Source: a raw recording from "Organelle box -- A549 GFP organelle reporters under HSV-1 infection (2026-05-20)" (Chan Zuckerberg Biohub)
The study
Live A549 human lung adenocarcinoma cells, each well carrying one GFP-tagged organelle marker, were left uninfected or given mCherry-tagged herpes simplex virus 1 (HSV-1) at MOI 3, and imaged on a spinning-disk confocal every 3 h.

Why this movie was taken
It is one of 16 infected fields (well C2) with the MAP4 marker; 9 uninfected fields (well D2) are the control. The collection records organelles and cell state with and without virus; this field was not chosen for what it shows. Four panels of one field: top left, GFP-MAP4 (microtubules), a maximum projection that may not span the cells' whole depth; top right, label-free phase, one plane; bottom left, the virus's mCherry, which fills infected cells, one plane; bottom right, Hoechst (DNA), one plane. Eight frames, at 0, 3, 6, 9, 12, 15, 18 and 21 h after virus was added; 0.349 µm per pixel. Contrast is fixed, with gamma 0.7 on fluorescence; the brightest parts can saturate. Bleaching, drift and focus are uncorrected. Cells can move, divide or detach unseen between frames. Fields of one well may overlap and are not independent replicates.

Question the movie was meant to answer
Do the microtubule marker, cell shape, nuclei and viral mCherry signal change over 21 h after virus is added, and if so when and in which cells?

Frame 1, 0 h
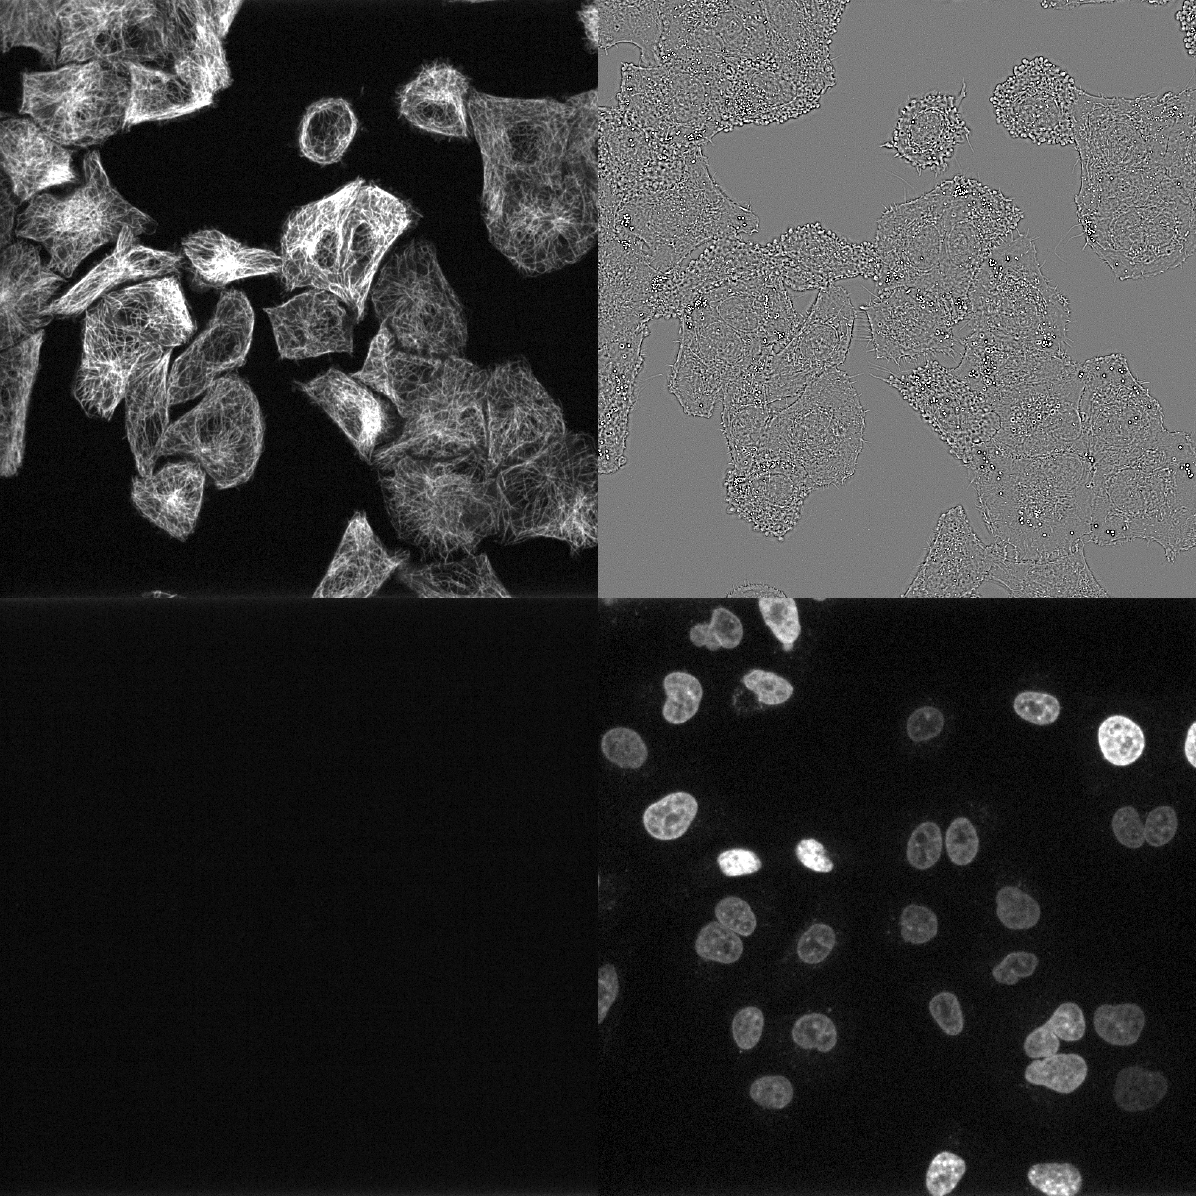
These A549 lung epithelial cells are spread in islands and still organised as uninfected interphase cells, the baseline HSV-1 is about to challenge. MAP4 binds along microtubules and stabilises them, so GFP-MAP4 reports the tracks that shape the cell and carry its cargo. In many cells the filaments converge on a bright spot near the nucleus, probably the centrosomal region, and fan out to the edge; others carry curved bundles along their margins.

From other work, incoming HSV-1 capsids ride dynein along these tracks to the nuclear pores and release their DNA into the nucleus, where viral genes are transcribed, genomes copied and new capsids built. The mCherry reporter should therefore appear only once viral gene expression is under way, and its absence here says nothing about which cells have taken up virus.

Hoechst shows smooth, oval nuclei with dark nucleoli and no obvious mitotic figures. The cells already differ: MAP4 and Hoechst intensities vary, some nuclei lie in close pairs, and a few cells are compact and granular in phase, including an isolated one whose microtubules form a ring around its nucleus. Later rounding must be judged against that existing variation. At MOI 3, random uptake would leave about 5% of cells without an infectious particle, so most could become infected.

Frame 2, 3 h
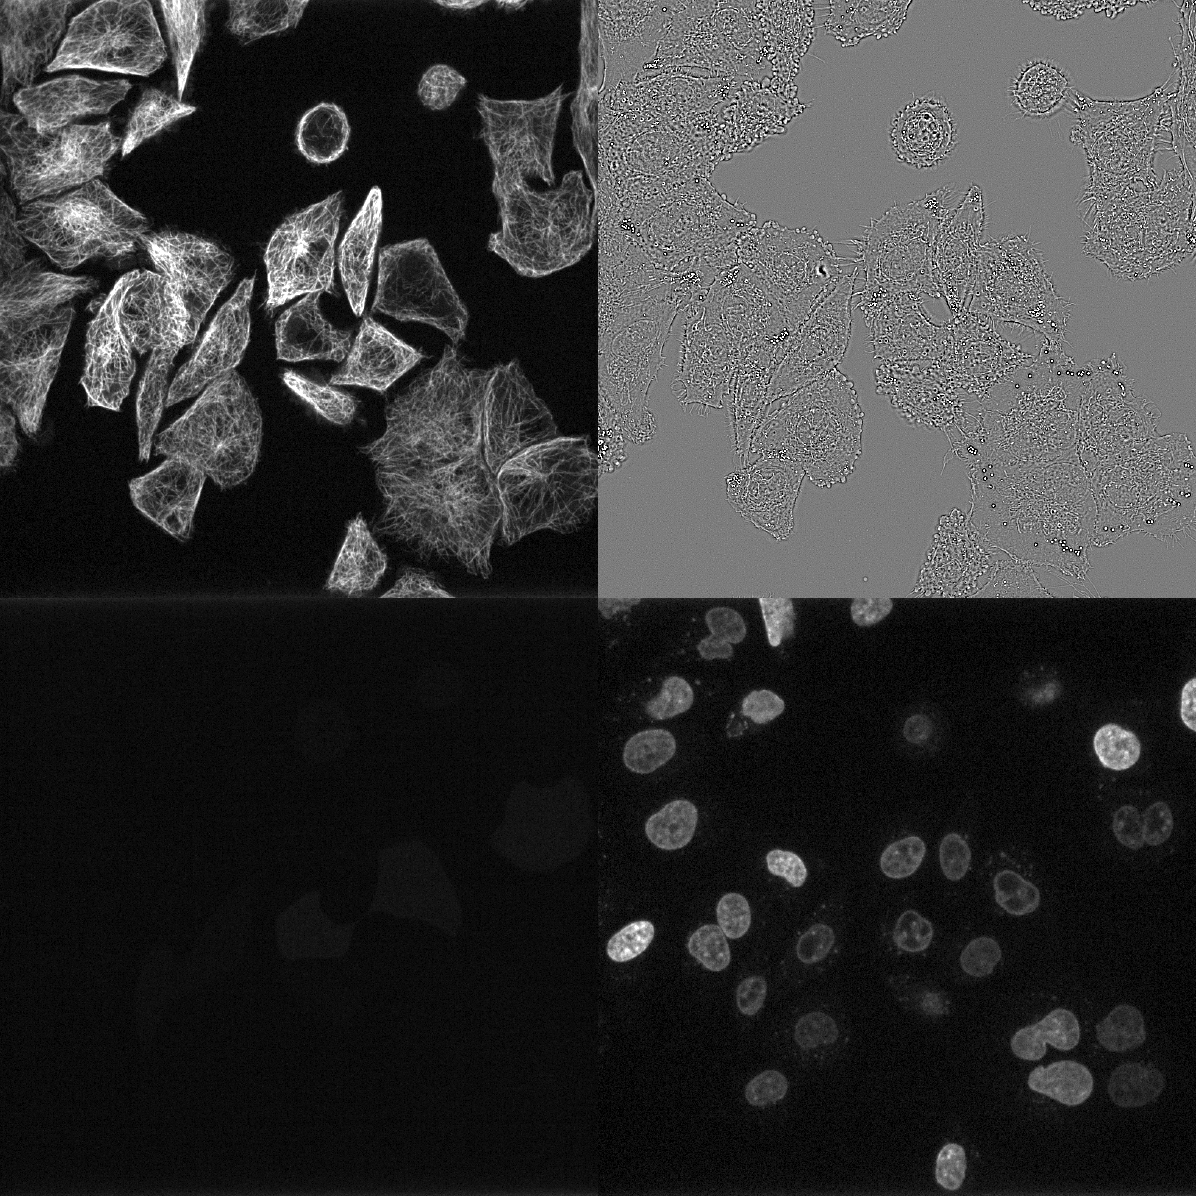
HSV-1 gene expression has begun in a minority of cells: faint mCherry clearly fills two neighbours in the central island and one cell at the right-hand island. Four more sit just above background: two spindle-shaped cells in the left-central group, the isolated cell and the compact cell near the right-hand island. Dark cells may still be infected but below detection.

The two central mCherry-positive cells have also reorganised their microtubules. At 0 h filaments crossed the whole cell; now MAP4 is sparse in the middle and follows the margins. Their nuclei show a more distinct Hoechst rim and darker interior, possibly because early viral replication compartments are displacing host chromatin, although a single plane cannot settle this. The right-hand positive cell keeps a converging array, so reporter expression does not immediately dismantle the network.

The compact cell near the right-hand island has shrunk and rounded, while the isolated cell, already round, has lost the blebs and spikes around its margin. Both carry a trace of mCherry, so early infection could contribute. Several central cells have also narrowed or pulled apart, most of them without mCherry, so ordinary motility or pre-existing stress could explain those changes as well.

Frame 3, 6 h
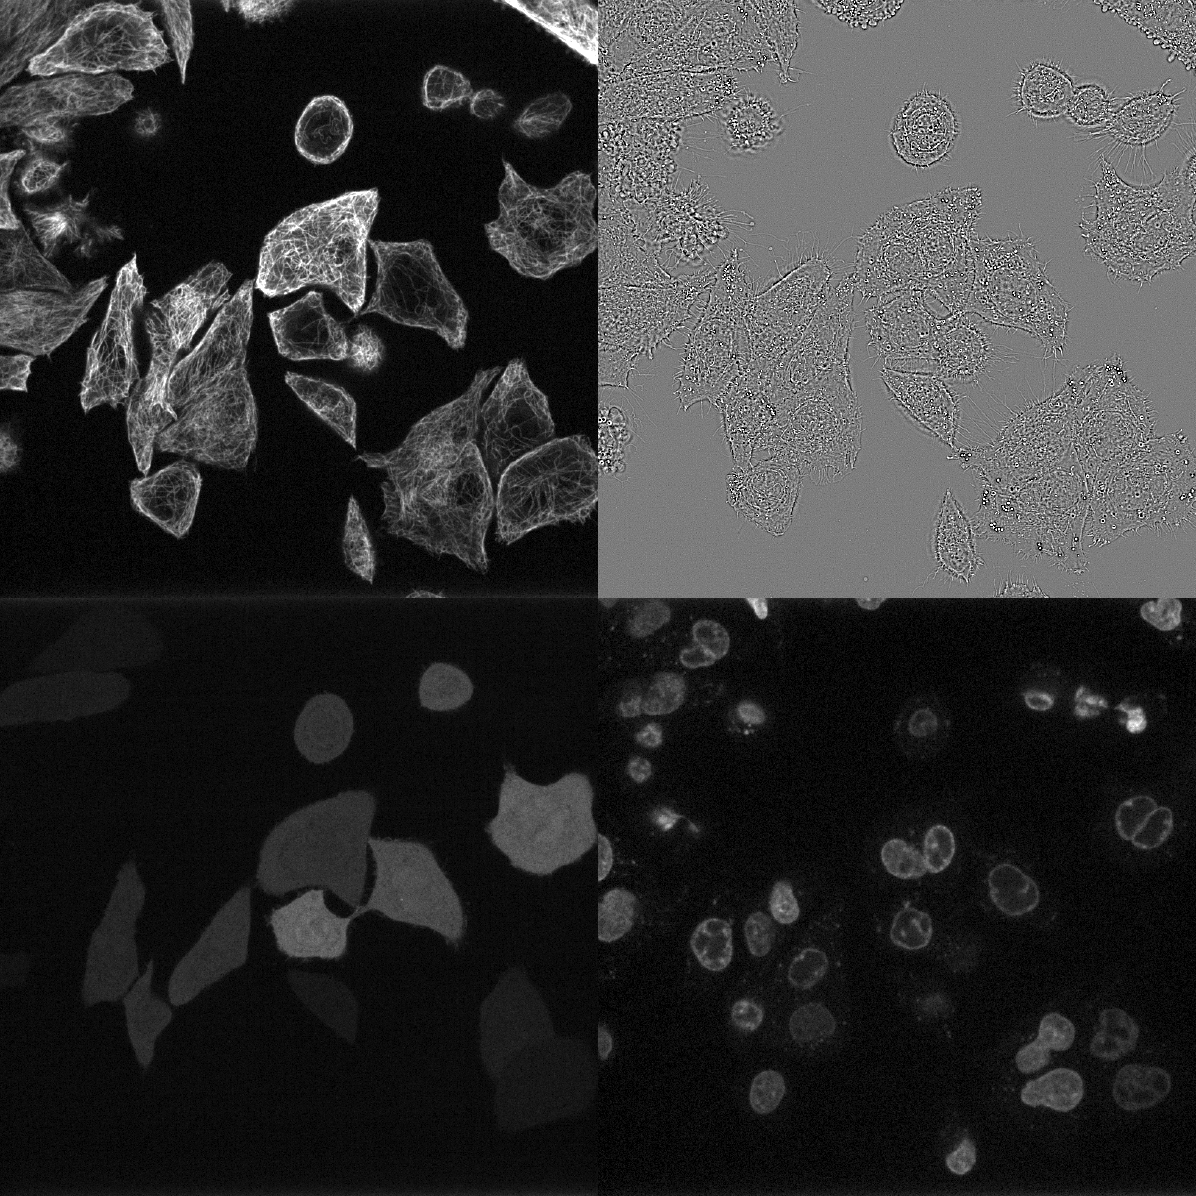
HSV-1 gene expression has spread from a few early cells to about fifteen: the first three are now clearly brightest in mCherry, while other cells are fainter, probably because they started later.

Nuclear change follows the same order. The brightest cells' nuclei, including the right-hand pair, now show a Hoechst rim around a dark, enlarged interior, strengthening the idea that replication compartments push host chromatin outward. Their microtubules are also remodelling: the two central cells keep marginal bundles and a few curved interior filaments, the right-hand cell's array has thinned although a small dense knot of filaments remains over its nuclei, and newly positive lower-right cells have thinned centrally. Their mCherry-negative neighbour keeps a denser mesh.

Two formerly separate central cells now share one outline, continuous mCherry and adjacent nuclei, one rimmed and one not, suggesting virus-driven fusion, although overlap is possible.

Several mCherry-negative cells have rounded, some with condensed Hoechst, while the three brightest cells stay spread and the next brightest, near the right-hand island, is compact. Rounding therefore does not simply track reporter expression. No clear mitotic plate is visible, so these cells may be stressed, dying or loosening their adhesion after infection that is not yet detectable.

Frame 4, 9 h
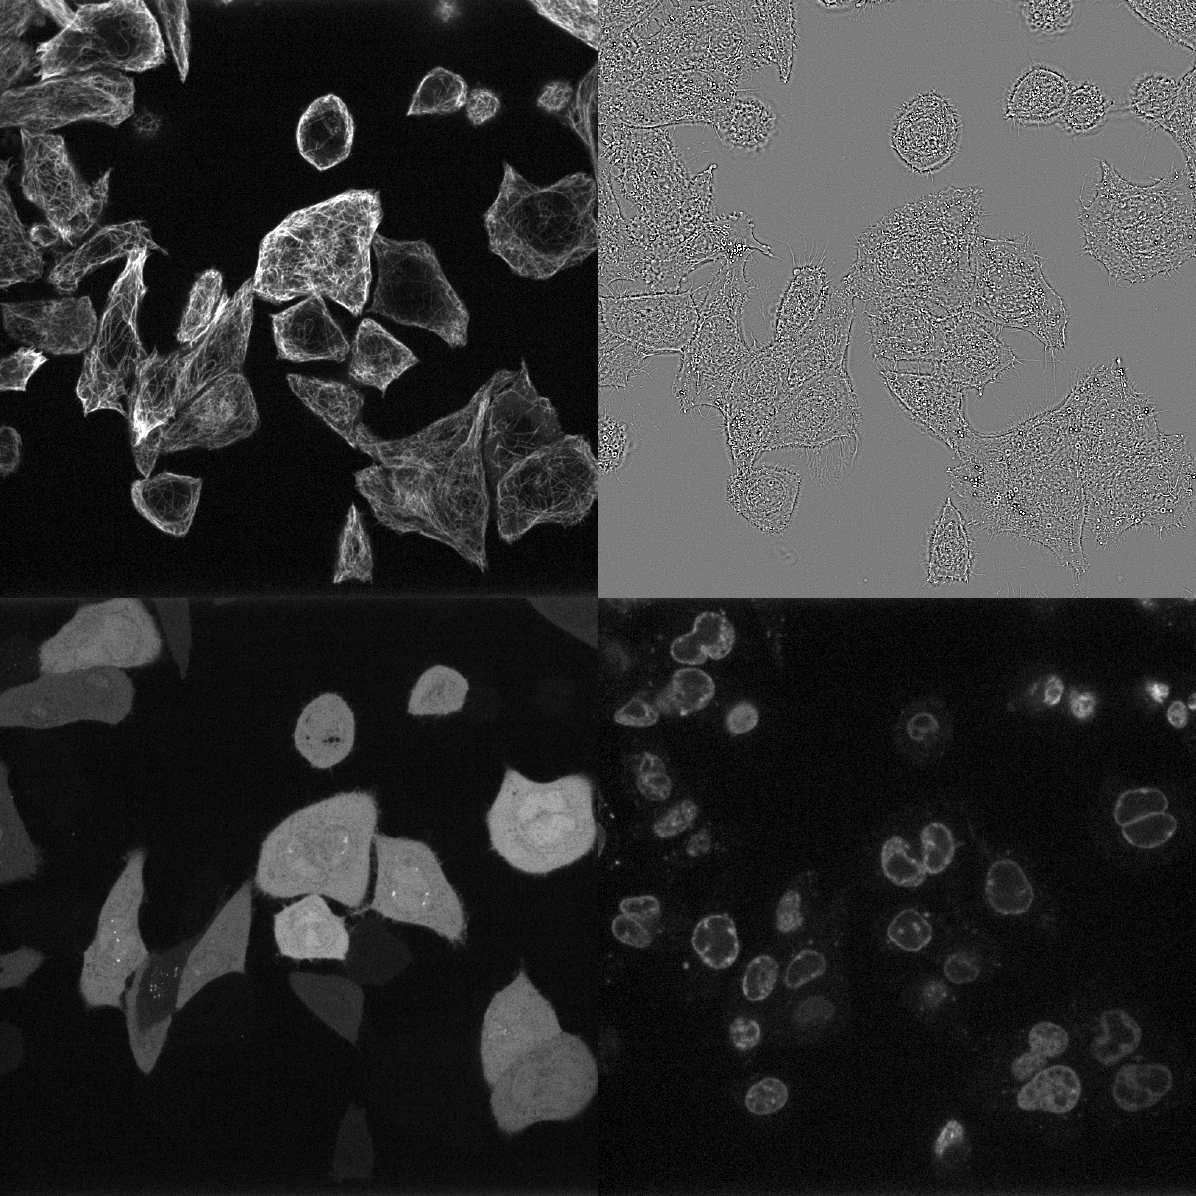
HSV-1 gene expression is now accelerating in the second wave of cells: those faint at 6 h approach the early cells' mCherry levels, while new faint cells appear, consistent with staggered infection. The nuclei follow the same sequence, with both nuclei of the large upper central cell now showing the Hoechst rim and cleared interior.

mCherry also forms bright puncta within several nuclei, even in one otherwise dim cell in the left-central island, and is enriched inside the right-hand cell's two nuclei. This reporter may be gathering at replication or assembly sites, but its fusion partner is unspecified, so aggregates remain possible.

Microtubule loss is uneven. The right-hand cell has now lost its converging array, leaving only fine filaments over its nuclei, and MAP4 filaments are sparse in the right central cell, yet the large upper central cell keeps a dense, coarser mesh despite strong mCherry. In other work the viral ubiquitin ligase ICP0, once it moves to the cytoplasm, bundles and then disperses microtubules [PMC2882321], so cell-to-cell timing could produce such differences.

Rounding proves reversible in some cells: the one in the central island has respread, now with faint mCherry, and cells in the left island also appear to have flattened.

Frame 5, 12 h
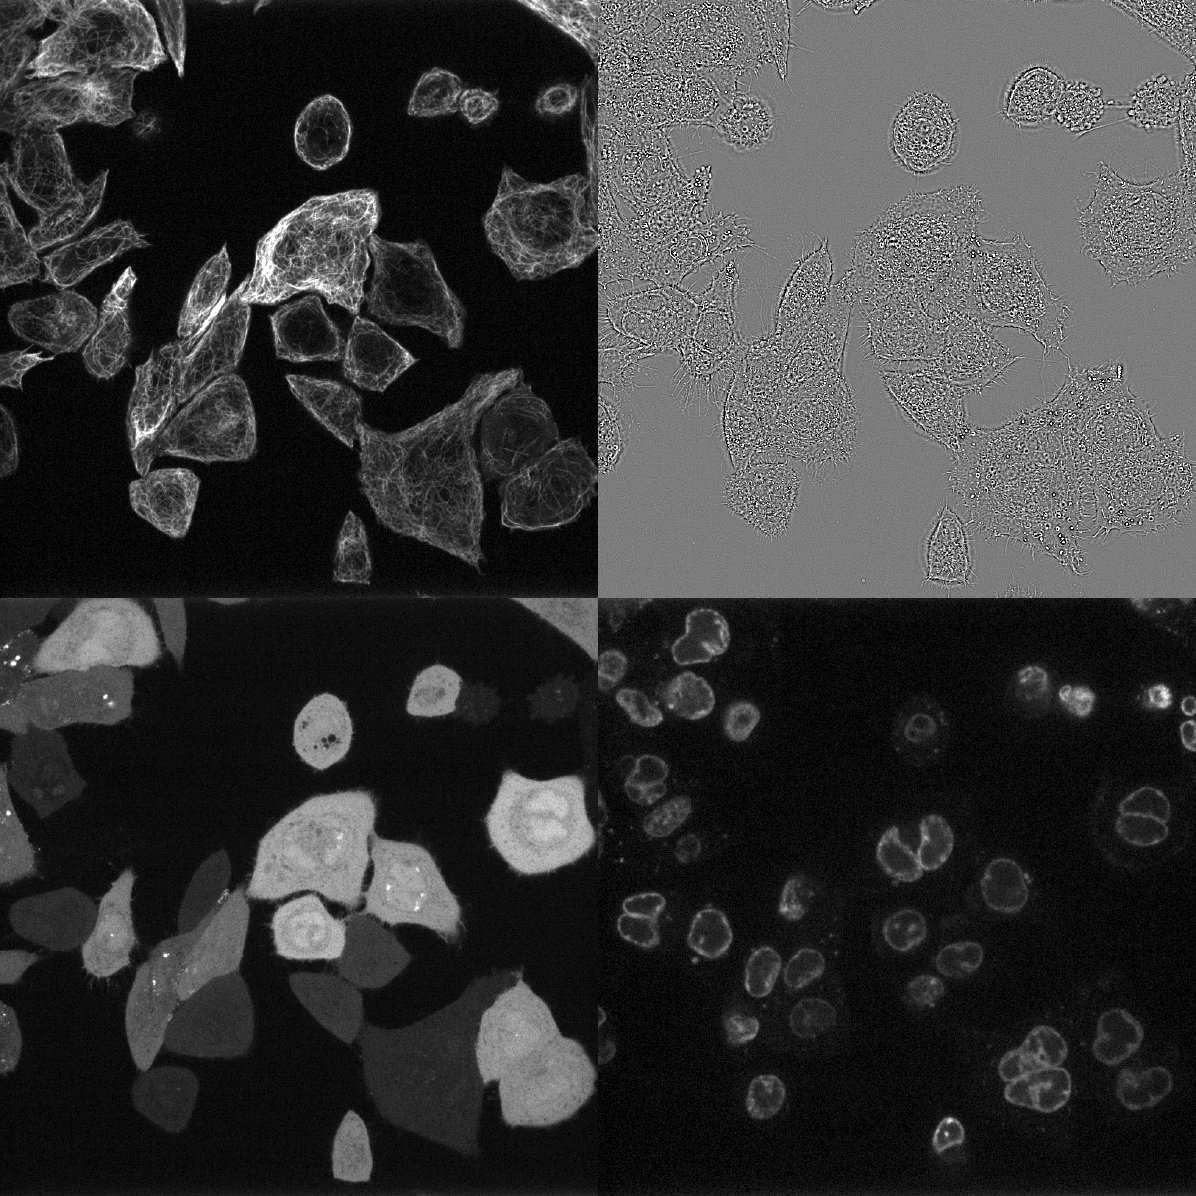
HSV-1 gene expression has now reached most of the field: mCherry covers over nine-tenths of the cell area, up from about two-thirds at 9 h. Faint mCherry fills previously dark cells, including the large multinucleate cell at lower right and several beside the left-central pair, while the small bottom cell has gone from faint to bright. These may be slow first-round infections or newly infected neighbours; 3 h sampling cannot separate them.

The large cell's nuclei already show rims and cleared interiors despite weak mCherry, so nuclear remodelling need not wait for strong reporter signal. In early cells, mCherry is increasingly enriched within nuclei, and the right central cell's puncta have enlarged, probably as viral protein accumulates or aggregates.

Microtubule loss also extends to dim cells: the dim cell beside the small bright central one has swapped its mesh for a marginal ring, yet the large cell keeps its mesh. The right-hand cell goes the other way, with denser curved filaments again over its nuclei. The upper central cell's array has become more uneven.

One bright left-central cell has retracted sharply, leaving fine fibres, and mCherry-excluding vacuoles have enlarged in the isolated round cell, suggesting growing stress.

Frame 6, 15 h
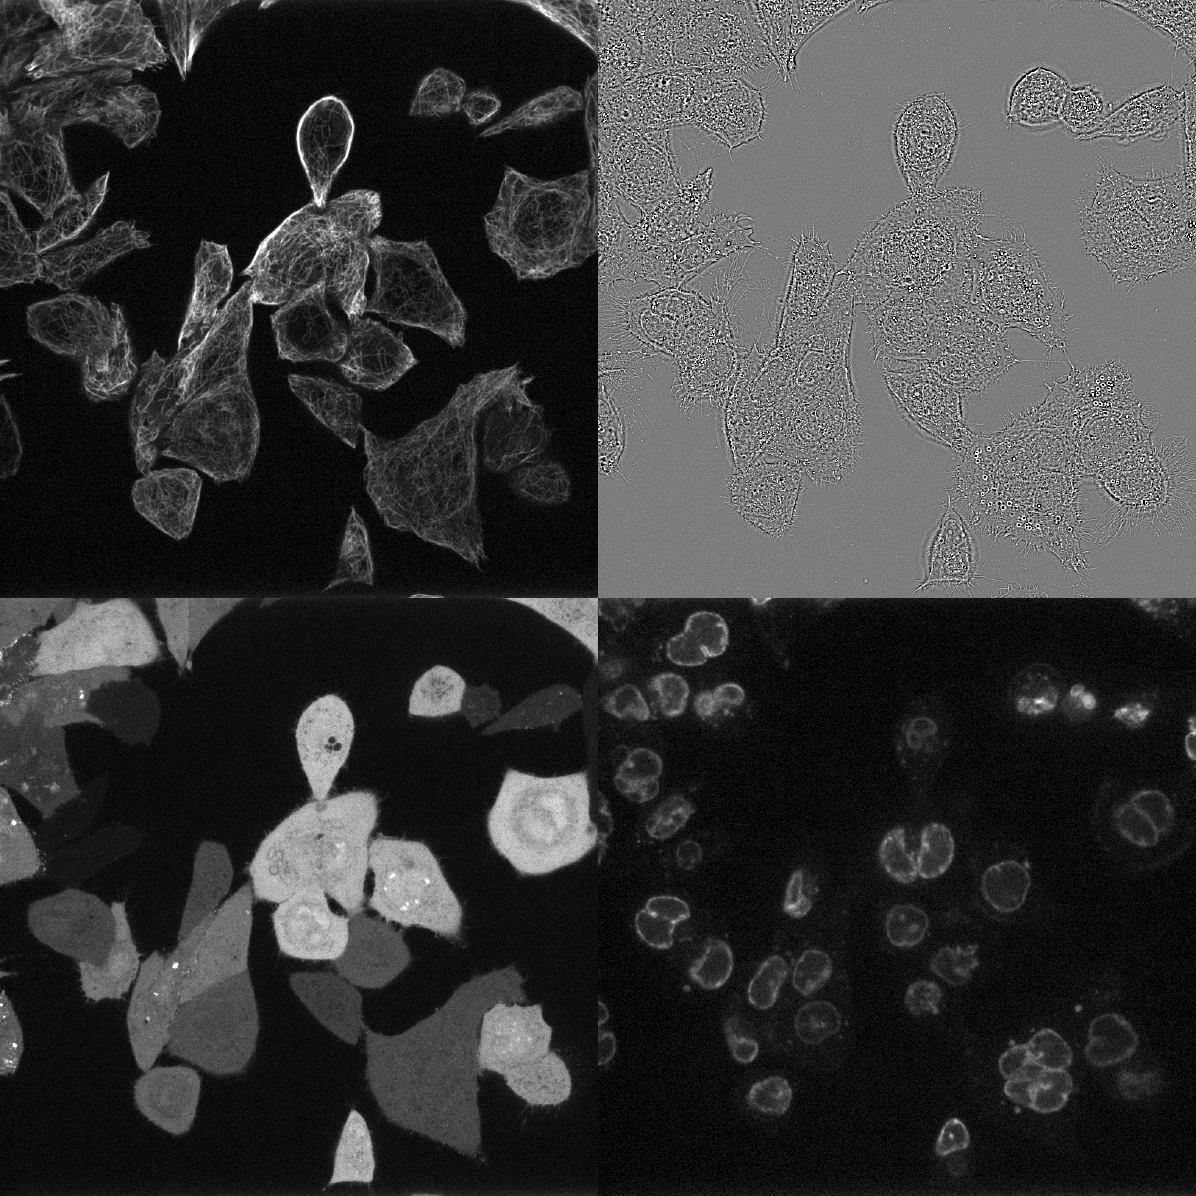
HSV-1 gene expression keeps rising in late-starting cells: mCherry roughly doubles in the large multinucleate cell and more than triples in the small cell below the left-central group. Most of the early cells rise only slightly, suggesting that their expression is slowing, but the isolated cell still gains by about half.

Strongly infected cells are now diverging. The lower-right pair has contracted, leaving fine fibres, with dimmer MAP4 and one nucleus faint or out of focus. The small bright upper-right cell has clumped Hoechst and mottled mCherry, possibly early death. The isolated cell, however, has drawn into a teardrop with MAP4 bundles converging on a tail that touches the upper central cell, so it can still polarise; its vacuoles are fewer. The upper central cell now abuts the small bright cell below, but separate MAP4 outlines leave fusion unproven.

Faint-mCherry compact cells in the left and upper-right islands have respread with filament arrays, so their rounding was reversible, although the upper-right cell's Hoechst stays condensed.

Interior filaments are visible again in the small bright central cell and its dimmer right neighbour, so microtubule loss here is not simply progressive.

